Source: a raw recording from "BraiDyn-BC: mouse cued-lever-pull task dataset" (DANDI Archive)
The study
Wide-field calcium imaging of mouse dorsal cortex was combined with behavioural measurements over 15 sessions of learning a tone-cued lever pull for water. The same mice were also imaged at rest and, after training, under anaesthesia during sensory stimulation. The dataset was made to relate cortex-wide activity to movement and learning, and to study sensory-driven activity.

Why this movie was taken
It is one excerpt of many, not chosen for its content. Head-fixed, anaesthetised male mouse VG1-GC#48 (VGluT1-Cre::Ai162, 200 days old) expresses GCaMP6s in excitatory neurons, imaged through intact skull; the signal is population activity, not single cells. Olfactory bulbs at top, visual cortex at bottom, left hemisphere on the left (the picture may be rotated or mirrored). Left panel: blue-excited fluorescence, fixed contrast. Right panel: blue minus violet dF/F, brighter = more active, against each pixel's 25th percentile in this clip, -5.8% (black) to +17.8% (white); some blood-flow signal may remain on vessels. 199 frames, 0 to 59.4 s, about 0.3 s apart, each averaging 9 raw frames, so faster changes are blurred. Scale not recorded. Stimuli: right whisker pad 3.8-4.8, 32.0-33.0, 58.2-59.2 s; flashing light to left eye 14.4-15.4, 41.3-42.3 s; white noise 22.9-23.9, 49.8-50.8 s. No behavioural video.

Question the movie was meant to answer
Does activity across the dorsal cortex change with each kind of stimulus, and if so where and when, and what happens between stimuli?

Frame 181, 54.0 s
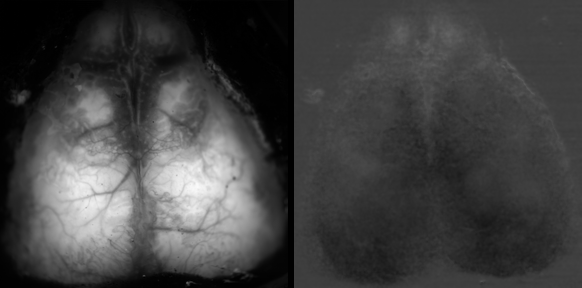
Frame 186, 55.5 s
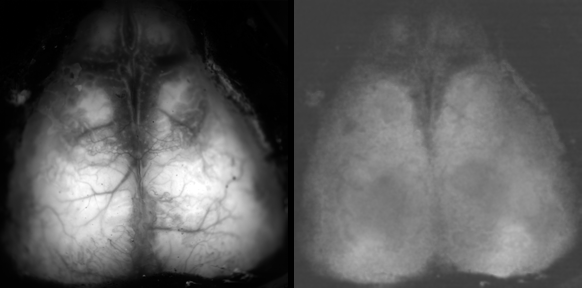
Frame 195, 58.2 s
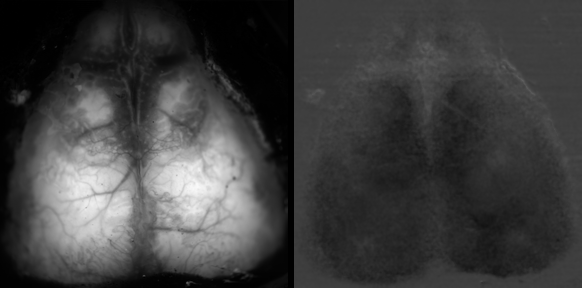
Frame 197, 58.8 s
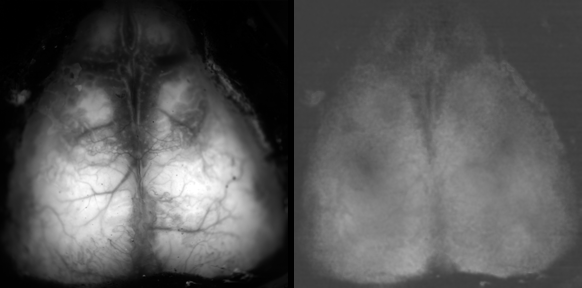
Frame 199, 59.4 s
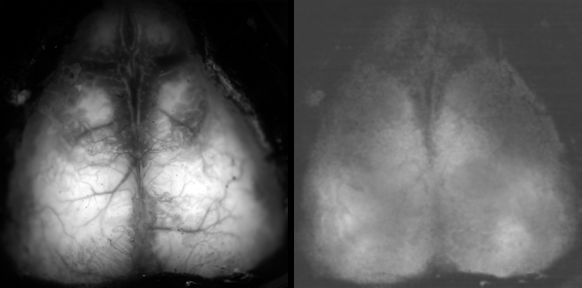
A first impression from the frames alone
A paired cortical module sits out one active state and then starts the next. Seen: at 55.5-55.8 s both patches form rounded, well-bounded low-activity islands while frontal and visual neurons are active. At 56.4 s they rise while most other cortex fades, and a bilateral state follows by 57.0 s. Patch-led starts also occur at 30.3, 47.4 and 48.9 s. At 52.5 s the right patch is again a rounded low island. Known: cells that have just been active are often less excitable because of adaptation and synaptic depression. Inference: the wave passes around a less excitable module, which is then fresh when its neighbours stop. The rounded, paired form suggests an areal or thalamic boundary. Distinct thalamic input could also explain the phase. The phase difference is clearer than its cause.

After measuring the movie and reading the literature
Twin cortical patches join one wave weakly, later lead
In an anaesthetised mouse, a mirror-image pair of patches (probably body or limb sensory cortex) joined one brain-wide wave late and weakly and then began rising before most of the rest of cortex, but across four recordings only 7 of 27 weak joinings were followed by such a start, not reliably more than the 10 of 59 seen otherwise.

The claim needs four tests. Whether weak joining predicts leading came out against it. Fine onset order, thalamic drive and excitability could not be tested.

During anaesthesia this mouse's cortex passes through waves about 1.8 s apart. Within them a mirror-image pair of patches, medial in the hind half of the brain, behaves as a module: after the cortex-wide signal is removed, a seed in either outlines both, and left and right deviations correlate at 0.82. The pair recurs in 3 of 3 other anaesthetised movies. Position suggests hindlimb/trunk somatosensory or adjoining parietal cortex; this is inference. There is no image shift, and island and starts appear in blue fluorescence alone, though the correction deepens the island.

The reader's picture is right about shape and partly wrong about meaning. At 54.9-56.1 s both patches are 1.5-2.3 points below what their surround predicts. But they do not sit out. A wave begins in frontal cortex at 54.6 s, and they follow, climbing about 9.7 points, two thirds of their usual range. They are late and relatively weak.

At 56.4 s the patch region rises while front and visual cortex fall, and a bilateral wave follows. The blob seen there lies anterolateral to the island and hardly overlaps it on the left (Dice 0.01-0.04). Decay correction restores overlap to about 0.6, so whether the same territory lagged and led depends on that correction and on 0.3 s averaging. Starts at 30.3, 47.4 and 48.9 s are clear and centred near the patch, outside listed stimuli.

In the main clip, 3 of 9 weak joinings and 1 of 20 other waves preceded a patch-led start (p 0.076; only 2/7 v 2/22 for late islands). In the other three movies, it was 4/18 v 9/39. Pooled: 7/27 v 10/59, p 0.39. Two of the seven pairs had the patch strongly active in between. Drive in one wave did not predict drive at the next start (rho -0.07, +0.16). Leaning the other way, pooled differences were positive at all 15 dependent threshold pairs, the lowest p being 0.06, and the other movies had modest power (0.55 for a true 50% rate). A weak tendency remains possible.

The best account is ordinary: slow waves have several origins, and this module is one, leading 4 of 29 starts here and 4 of 21 two days earlier. The nearest opened paper, PMC5401891, shows several wave patterns with different origins; PMC5648115 shows homotopic front-back structure. The source passages read do not report this sequence. What is left as new is one described example.

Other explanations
1. Adaptation/freshness (about 12%). For: the 55-57 s sequence; 3/9 v 1/20 in main; pooled at strict thresholds 7/21 v 7/65, shift p 0.06; pooled with decay tau 1.0-1.5 s 9/27 v 10/59, p 0.08. Against: pooled at the preset threshold 7/27 v 10/59, two-sided Fisher p 0.39; 0 of 15 threshold pairs below 0.05; other movies 4/18 v 9/39; event rho near zero. Of the 7 island-then-lead pairs, 2 had the patch strongly active in between (z 2.0 and 1.8), so it was not resting. In the main case it was not silent. The strongest start (164) had no preceding island. Excitability was not measured.
2. Thalamic or callosal drive to the pair: could explain bilateral starts; compatible with the best explanation; untestable here.
3. Artefact of blood flow, motion or display (about 3%): no shift, present in blue-only signal, areal shape. Separate violet frames not available.
4. Projection and averaging: nine-frame (0.3 s) averaging hides onset order below 0.3 s; per-pixel baseline and regional gain make a late patch look lower; decay keeps earlier activity visible. None creates the pair or its sign change, but they can shift where the 56.4 s start lies and could make a fast wave look like a local start. The 60 s excerpt limits counts.
5. Stimulus response (under 3%): islands at 52.5 and 55.5 s and starts at 30.3, 47.4, 48.9, 56.4 s are outside all listed stimuli.

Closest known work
Nearest: PMC5401891 (opened): mouse voltage imaging under barbiturate; global slow waves fall into a few patterns with different origins and directions (somatosensory to visual, somatosensory to retrosplenial, visual to motor). Same: variable origin, local/global continuum. Differs: voltage indicator, waves covering at least 50% of cortex; in the passages read, no test of one area weak in one wave and leading the next. Left as new: only the description of one paired module switching from late follower to early starter in successive waves.
PMC5648115 (opened passages): GCaMP6 under ketamine/xylazine; homotopic maps and front-back anti-correlated delta structure; no event sequence seen.
PMC10011502 (opened passages): GCaMP6f, one hemisphere, ketamine/xylazine; three propagation modes per mouse; mainly antero-posterior; model with adaptation. No paired-island test seen.
PMC7026117 (opened passages): spontaneous hindlimb, forelimb and whisker motifs in mice.
PMC5328594 (opened passages): cites Mohajerani 2010 and 2013 on mirrored bilateral slow waves and alternating motifs (not found in search, not opened); links thalamic neurons to cortical sequences.
PMC9722264, PMC7329332: abstracts only. Kuroki et al. 2018: a reference only, not found in search; a lead.

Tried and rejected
Patch versus ring half-rise timing: no lead above 0.1 s in either movie; insensitive, since it missed the visible starts at 159 and 164, so not used. Raw residual correlation, prior wave to next onset, was +0.41 in main and +0.14 in the earlier session, opposite to adaptation, but decay biases it upward; decay-corrected drive was preferred. Right-side island segmentation at 186-188 without global regression was unstable and replaced. The weak-prior tertile also led no more clearly: 2/10 v 2/19 and 2/7 v 2/14. Awake pull and body-movement maps did not identify the patch. Not possible here: 30 Hz onset order, separate violet frames, atlas overlay, thalamic recording, perturbation.

